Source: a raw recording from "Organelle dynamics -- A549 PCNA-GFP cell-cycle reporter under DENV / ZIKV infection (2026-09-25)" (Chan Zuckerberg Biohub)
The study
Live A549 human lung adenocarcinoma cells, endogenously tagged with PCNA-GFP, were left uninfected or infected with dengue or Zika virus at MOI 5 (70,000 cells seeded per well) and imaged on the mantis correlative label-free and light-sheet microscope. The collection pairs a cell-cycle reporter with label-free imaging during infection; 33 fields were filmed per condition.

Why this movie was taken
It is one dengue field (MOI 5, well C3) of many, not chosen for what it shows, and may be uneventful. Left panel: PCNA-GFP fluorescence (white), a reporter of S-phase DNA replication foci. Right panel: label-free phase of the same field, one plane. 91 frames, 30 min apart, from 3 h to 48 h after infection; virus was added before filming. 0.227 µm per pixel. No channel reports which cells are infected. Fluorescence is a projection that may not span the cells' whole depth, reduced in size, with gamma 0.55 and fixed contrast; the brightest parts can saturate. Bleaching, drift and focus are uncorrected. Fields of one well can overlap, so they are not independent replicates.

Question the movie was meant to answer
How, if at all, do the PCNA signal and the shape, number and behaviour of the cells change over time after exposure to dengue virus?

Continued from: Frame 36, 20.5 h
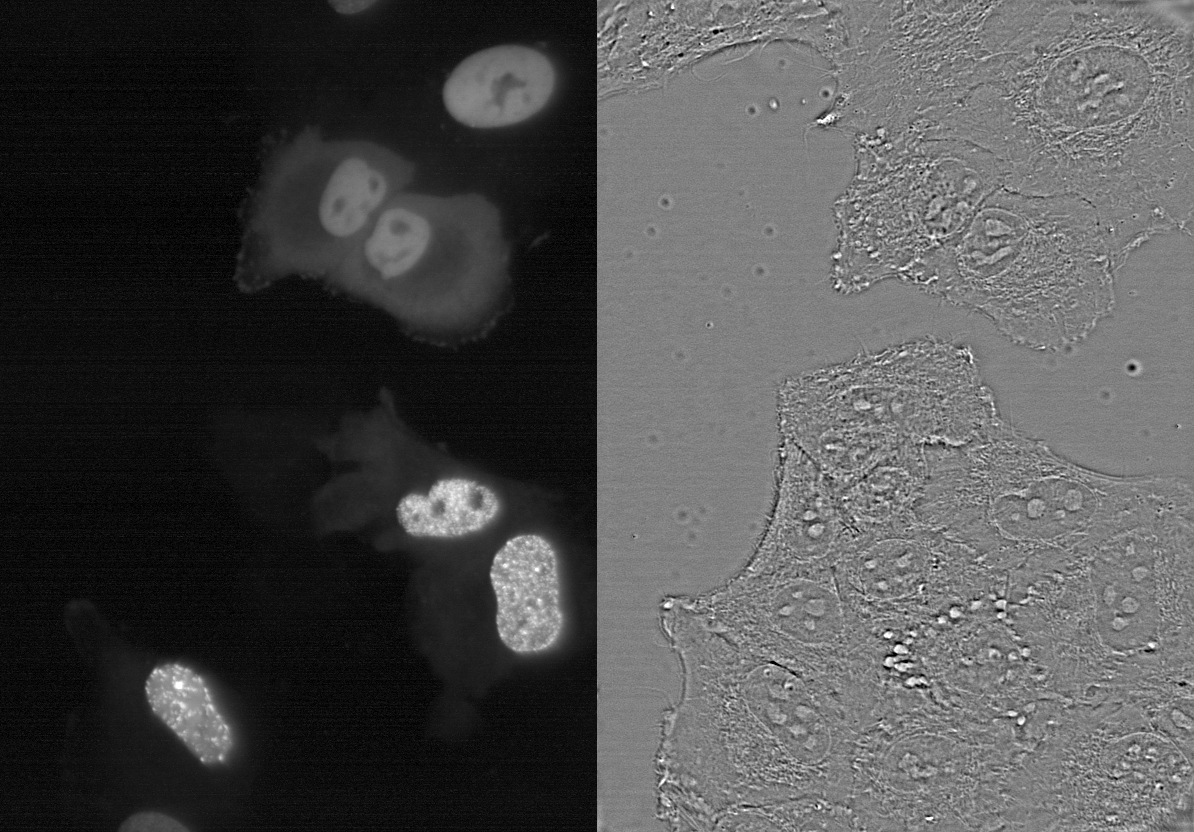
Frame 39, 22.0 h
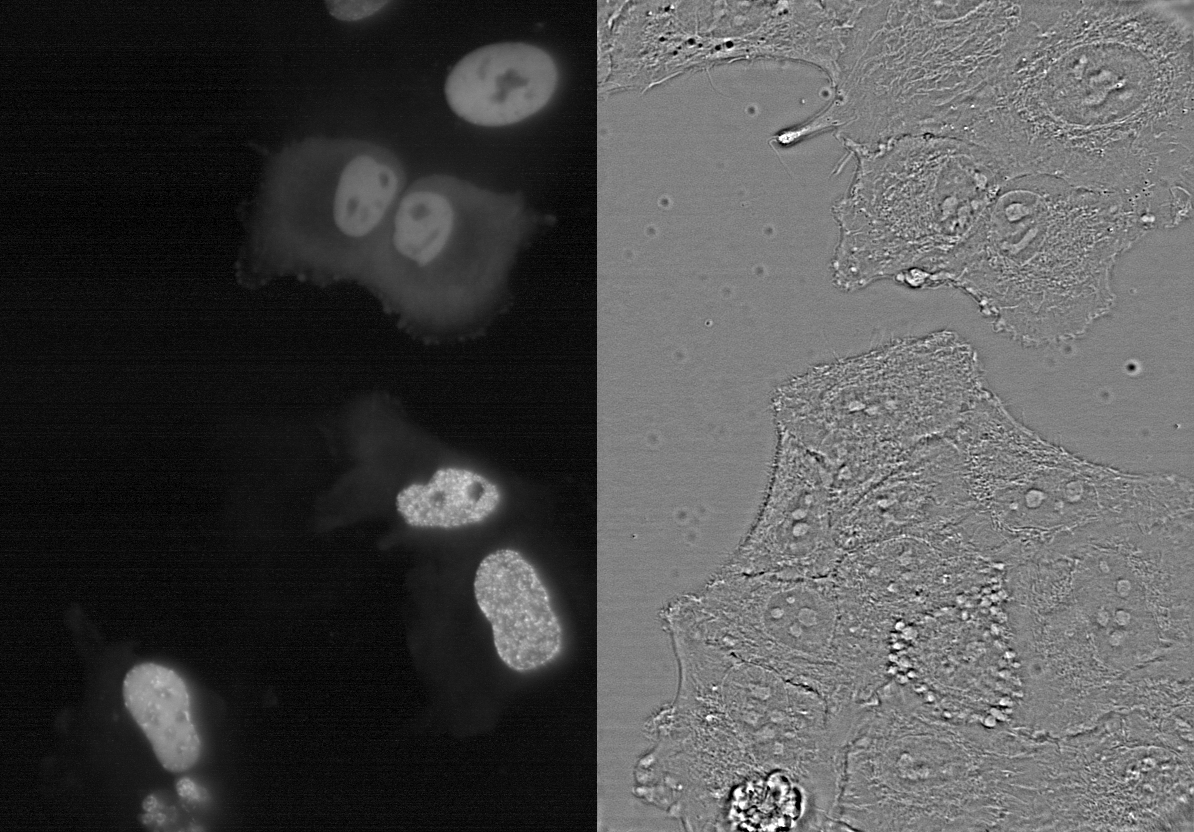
A labelled cell at the lower edge of the field is probably dying, the first likely death seen here. By 21.5 h it has contracted into a densely blebbed body, and by 22 h it is a compact cluster of large, refractile blebs with PCNA in separate, unequal clumps. That fits apoptosis, in which actomyosin contraction drives blebbing and the nucleus breaks up. Blebbing division is less likely because there are no paired, equal lobes, though the frame edge hides part of the cell. Dengue could have triggered it, but so could spontaneous death, and its neighbours stay spread.

The adjacent lower island cell loses its last peripheral foci gradually, and its PCNA is nearly smooth by 22 h. It is therefore entering G2 after about 13 h of S phase. The right-edge cell keeps a fine mesh, so its brighter foci at 20.5 h did not signal imminent completion.

The refractile vesicles now ring the lower-island nucleus, still of unknown cause. The upper neighbour's apparent G2 reaches 8.5 h.

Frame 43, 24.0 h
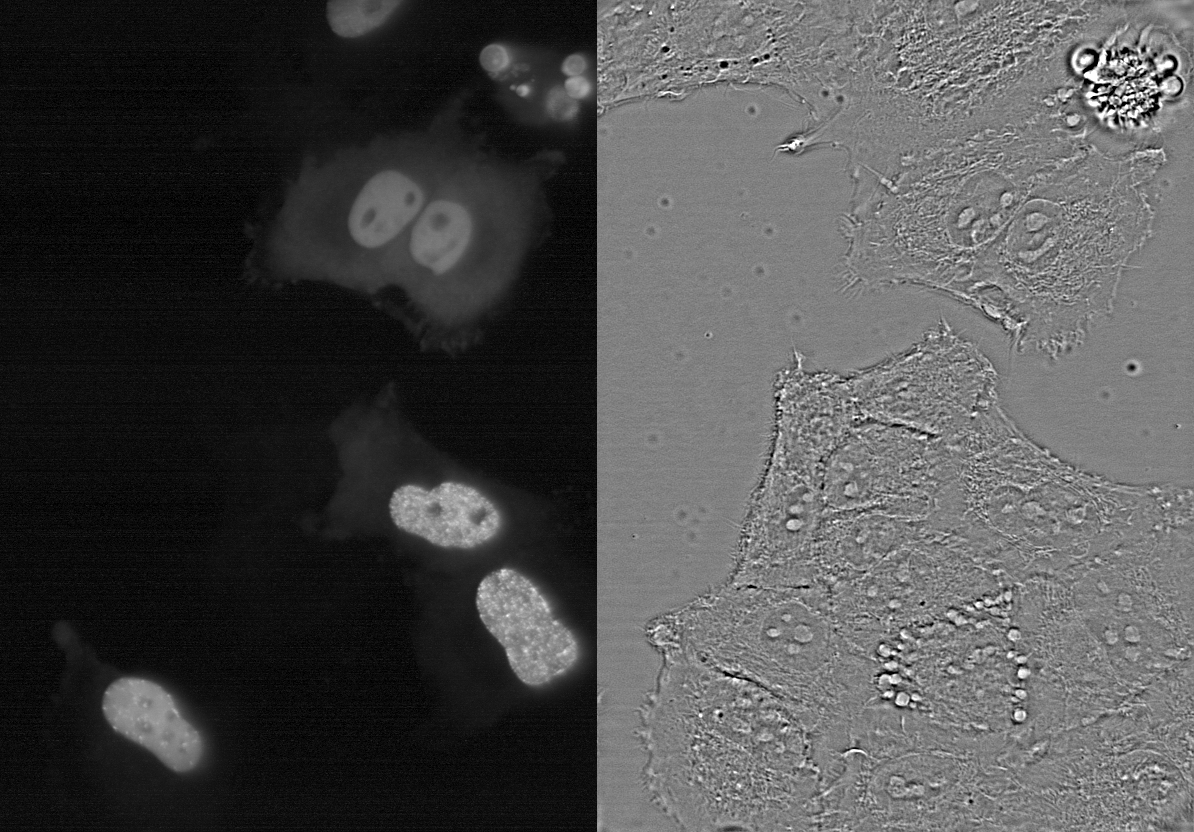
The upper neighbour has most likely died after roughly 9.5 h in apparent G2. Its PCNA is still smooth around dark nucleoli at 23 h, but by 23.5 h the cell has collapsed into a granular body with large blebs, and PCNA sits in separate, unequal bodies. Normal mitosis would spread the clamp through the whole cell, so rapid apoptosis-like death fits better; a brief failed mitosis between frames remains possible. Its long G2 may have been stress rather than ordinary variation. Dengue could be the cause, but infection is unmarked. The earlier dying cell leaves the field.

The upper daughters survive, with smooth nuclear PCNA fitting G1. They extend membrane into the vacated space, and the boundary between them becomes hard to see, perhaps through overlap.

The right-edge cell still replicates after about 13.5 h, with some coarser foci. Its island neighbour, about 7 h into S phase, loses most of its mesh at 22.5–23.5 h and regains it by 24 h, perhaps a lull between early and later replicating domains. The lower island cell keeps a few rim dots, so its S-phase exit is not fully complete.

A nearly unlabelled cell at the island's top edge divides: it contracts at 23 h, is two bodies joined by a narrow bridge at 23.5 h and re-flattens as two adjoining cells by 24 h. Cycling therefore continues beside death.

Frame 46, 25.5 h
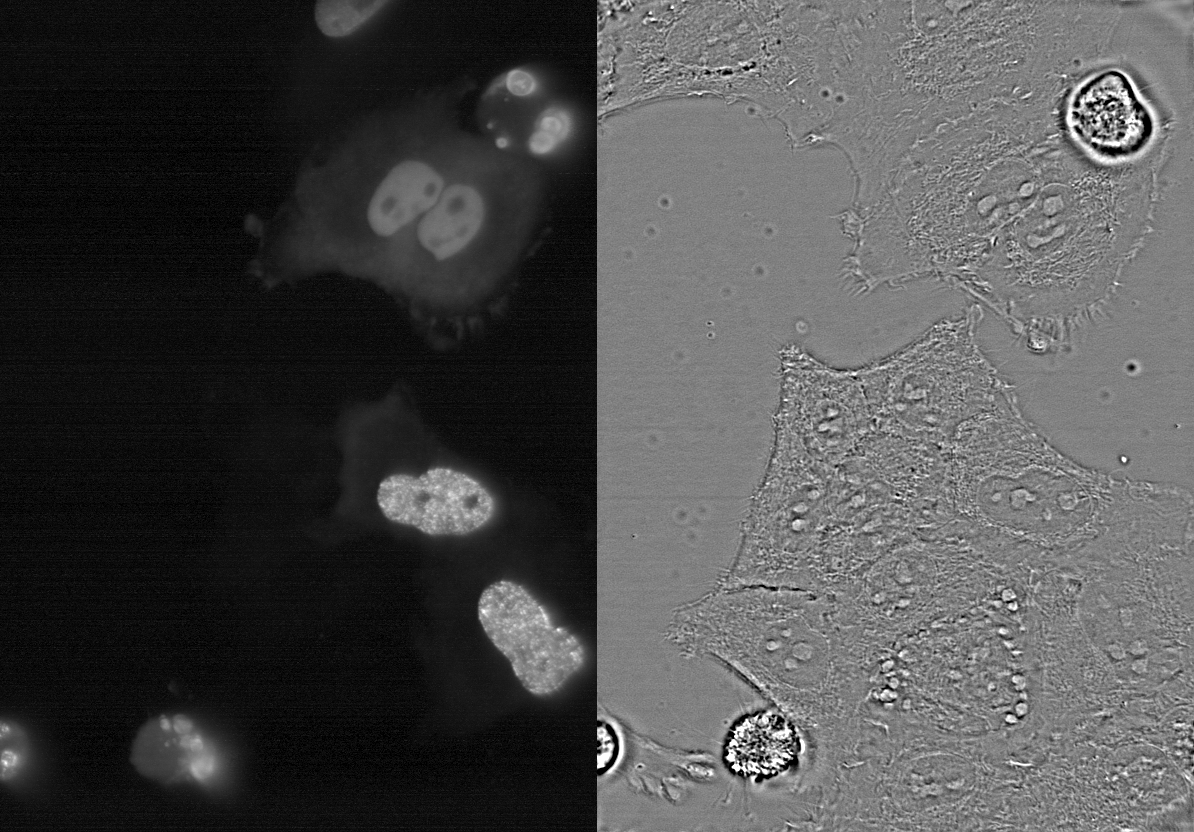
The lower island cell dies soon after finishing most of its DNA replication, the third likely death here. At 24 h it is spread, with PCNA smooth except for rim dots. By 24.5 h it has rounded into a granular body and its PCNA has collapsed into a compact, irregular mass; by 25.5 h this has split into unequal bodies amid diffuse signal. Mitosis would disperse the clamp, so nuclear condensation and fragmentation in apoptosis fits better. All three dying cells are labelled, but such nuclei are easiest to judge; dengue remains a possible, unproven cause.

A rounded body with clumped PCNA appears beside it, probably the earlier dying cell drifting back. The upper neighbour's corpse loses its blebs and never recovers, supporting death over failed mitosis.

The right-edge cell still replicates after about 15 h, and its neighbour after 8.5 h. The upper daughters' nuclei stay pressed together, but by 25.5 h a brighter wedge of cytoplasmic PCNA begins to show beside them, as if two cell sheets overlap there; this favours two closely packed daughters over a failed cytokinesis. The vesicle-ringed cell remains spread.

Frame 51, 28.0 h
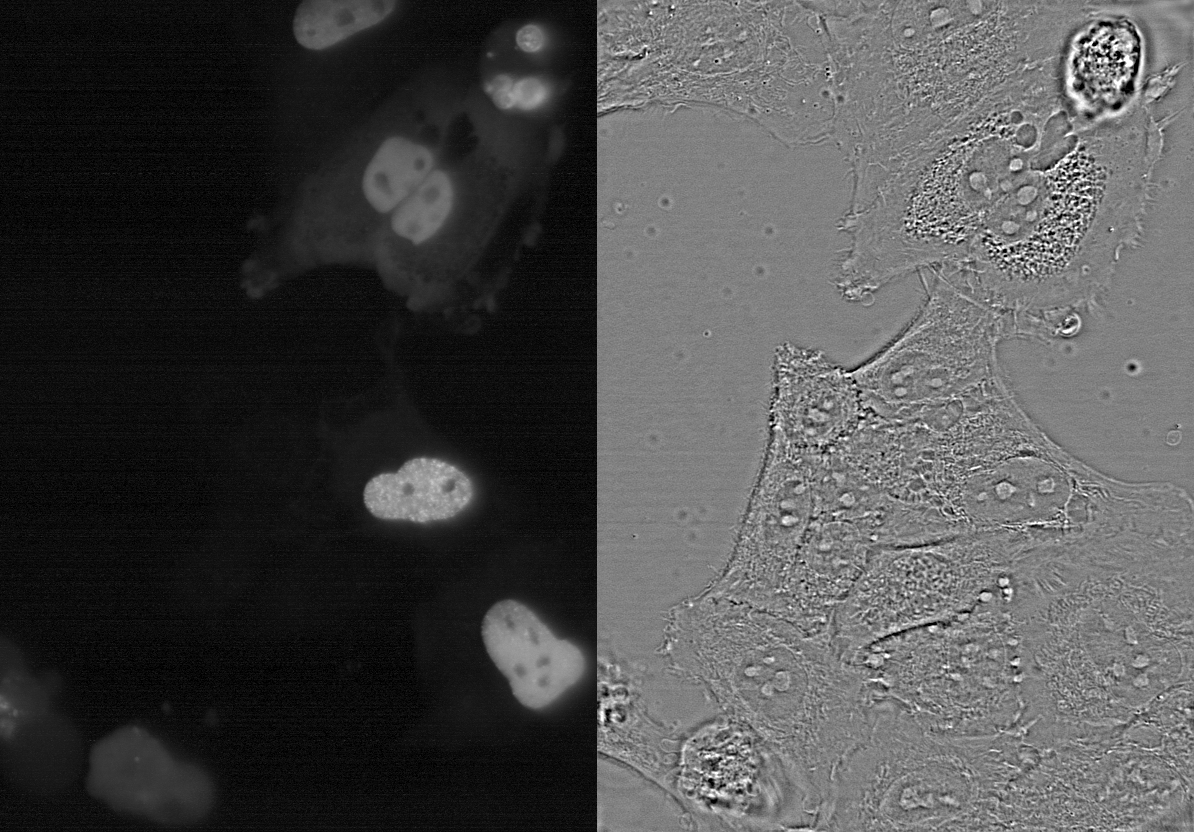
The two upper daughters fill with vesicles, the sharpest cytoplasmic change so far. Granules appear around both nuclei at 26 h, are dense by 26.5–27 h and persist, while large PCNA-free vacuoles open beside the nuclei, next to the corpse. Both nuclei keep smooth PCNA and the margins stay spread, so this is stress without evident death. Where their sheets meet beside the nuclei, cytoplasmic PCNA is about twice as bright at 26.5–27 h as on either side, as expected where one cell lies over another, so two sisters seem to have become vesiculated together. Swollen endolysosomes, dilated ER or lipid droplets are all possible; dengue remodels ER, but nothing here shows infection.

The right-edge cell loses its foci between 26.5 and 27.5 h, leaving smooth PCNA. It has thus entered G2 after about 17 h of S phase, longer than its neighbours. The other replicator keeps a weaker mesh after 11 h.

The corpse of the lower island cell loses its PCNA clumps by 27 h, leaving a dim, diffuse signal, and is less refractile by 28 h, probably through secondary necrosis. Above the vesicle-ringed cell, a neighbour turns granular and sharply bordered at 28 h, perhaps contracting.

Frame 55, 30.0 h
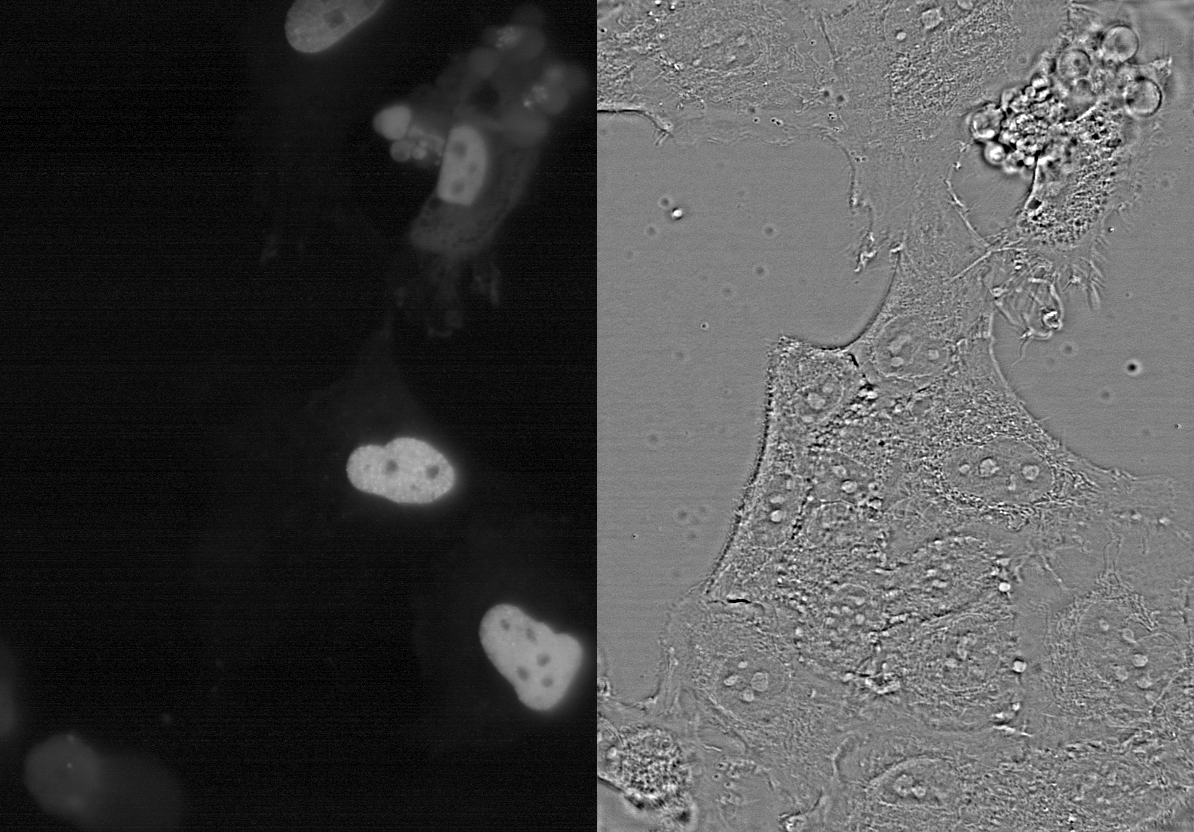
One of the upper daughters dies abruptly in apparent G1, about 15.5 h after the division, making it the fourth likely death here. Its nucleus is smooth and intact at 29.5 h, but by 30 h PCNA sits in unequal fragments, the cell is a refractile, blebbed mass and its broad skirt has withdrawn, all fitting apoptosis. Its sister keeps an intact nucleus, though its cytoplasm now looks narrower without the overlapping cell. One nucleus collapsing alone confirms that these were two separate cells. Their perinuclear granules had thinned by 29 h, so vesicle build-up did not rise steadily toward death. Dengue remains a possible, unmarked cause.

The granular island cell at 28 h was probably entering mitosis: it is a compact, two-lobed body at 28.5 h and re-flattens by 29.5–30 h, with two nuclei now near its site. Division therefore continues beside death.

The remaining replicator's mesh fades to near-smooth PCNA by 29 h, after about 12 h, without a clear stage of few, large late-S foci; it is probably entering G2. The right-edge cell stays G2-like. The old upper corpse swells into dim, PCNA-filled blebs, consistent with secondary necrosis.

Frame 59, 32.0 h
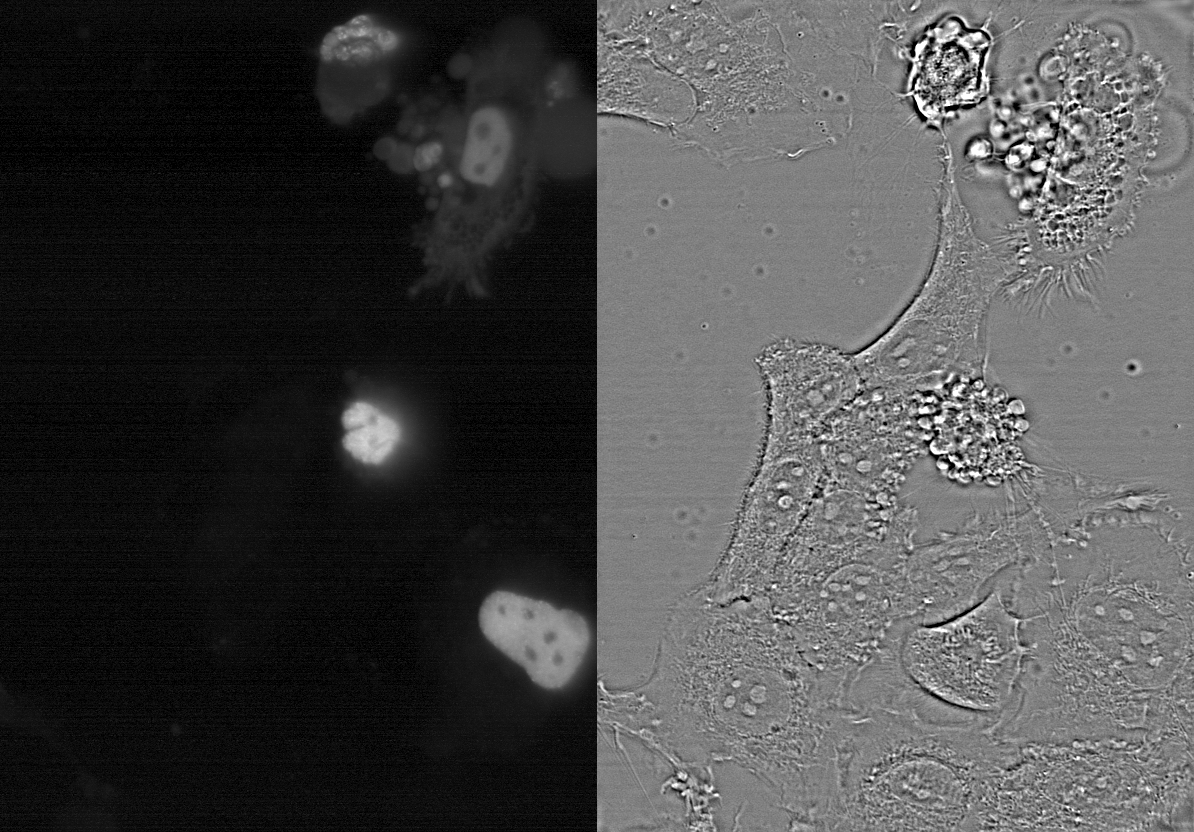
Two more labelled cells die within an hour of each other, probably the fifth and sixth deaths here. The one at the top edge has a smooth, intact nucleus at 30.5 h; by 31 h it is a blebbed body trailing a retracting arm, and by 31.5–32 h its PCNA lies in unequal clumps. The last replicator is still spread at 31.5 h, its PCNA nearly smooth, then by 32 h is a ball of blebs around a shrunken, lobed PCNA mass. The clamp condenses rather than dispersing, favouring apoptosis over mitosis. Like the lower island cell, it dies within about 3 h of finishing S phase, but a sister died in apparent G1, so one vulnerable phase does not explain every death. Dengue remains an unmarked candidate.

The surviving upper daughter keeps an intact nucleus while its cytoplasm becomes a honeycomb of vacuoles, suggesting renewed stress. The right-edge cell stays G2-like after about 5 h. A nearly unlabelled lower-island cell contracts sharply at 32 h; retraction, mitosis and early death all remain possible.

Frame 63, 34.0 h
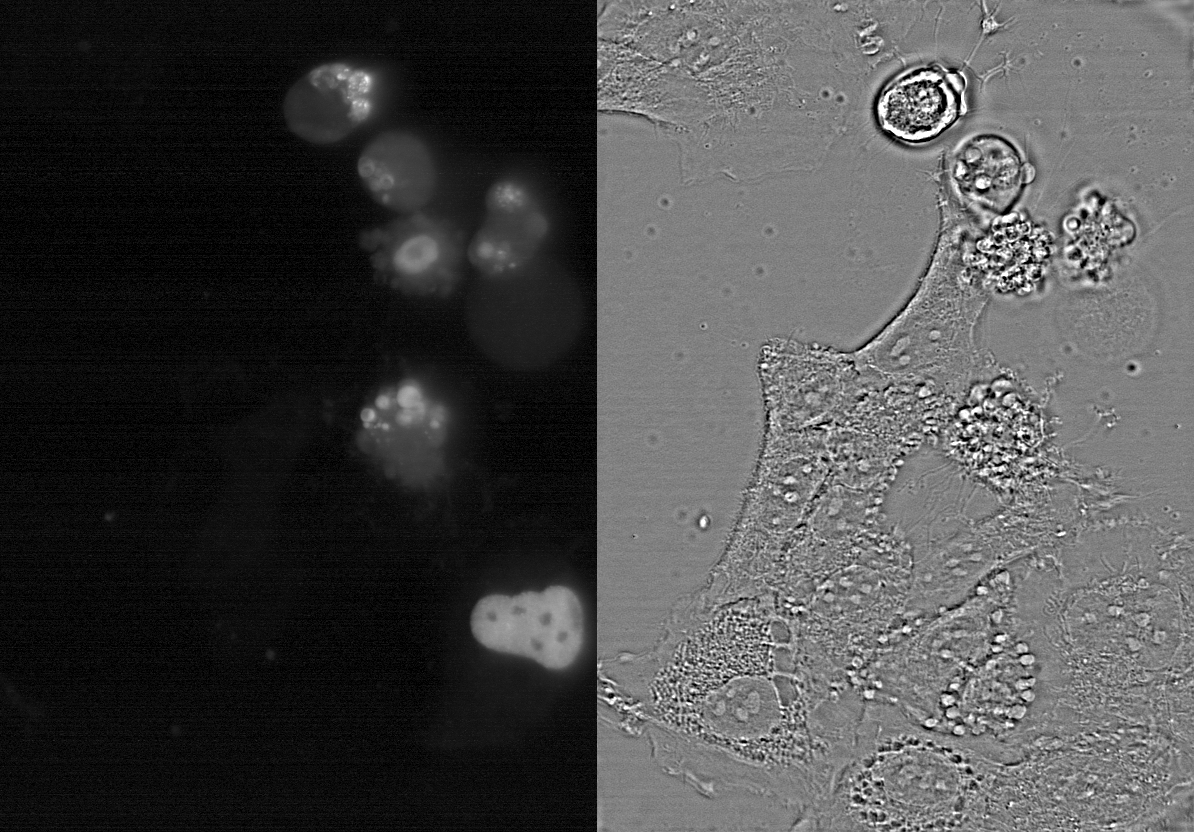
The surviving upper daughter dies within one interval, making it probably the seventh death here and the second from that division. Its nucleus is smooth and intact at 33.5 h, while its vacuoles have merged into fewer, larger ones. By 34 h it is a granular, blebbed ball around a shrunken oval of PCNA, about 19.5 h after division, with no S phase seen. The compact clamp favours nuclear condensation in apoptosis over mitosis.

The former replicator's PCNA mass breaks into bright bodies by 32.5 h, confirming its death, then dims as signal spreads diffusely, probably through membrane leakage. The sister's corpse swells from blebs into a balloon, fitting secondary necrosis.

The lower-island cell that contracted was dividing: two-lobed at 32.5 h, it becomes two re-spreading bodies with blebbed margins. Meanwhile, one neighbour fills with vesicles from 32.5 h and another's perinuclear ring thickens; both stay spread. The upper daughter's vacuolation preceded death, but their fate and infection remain unknown. The right-edge G2-like nucleus is now the only intact, brightly labelled one in view.

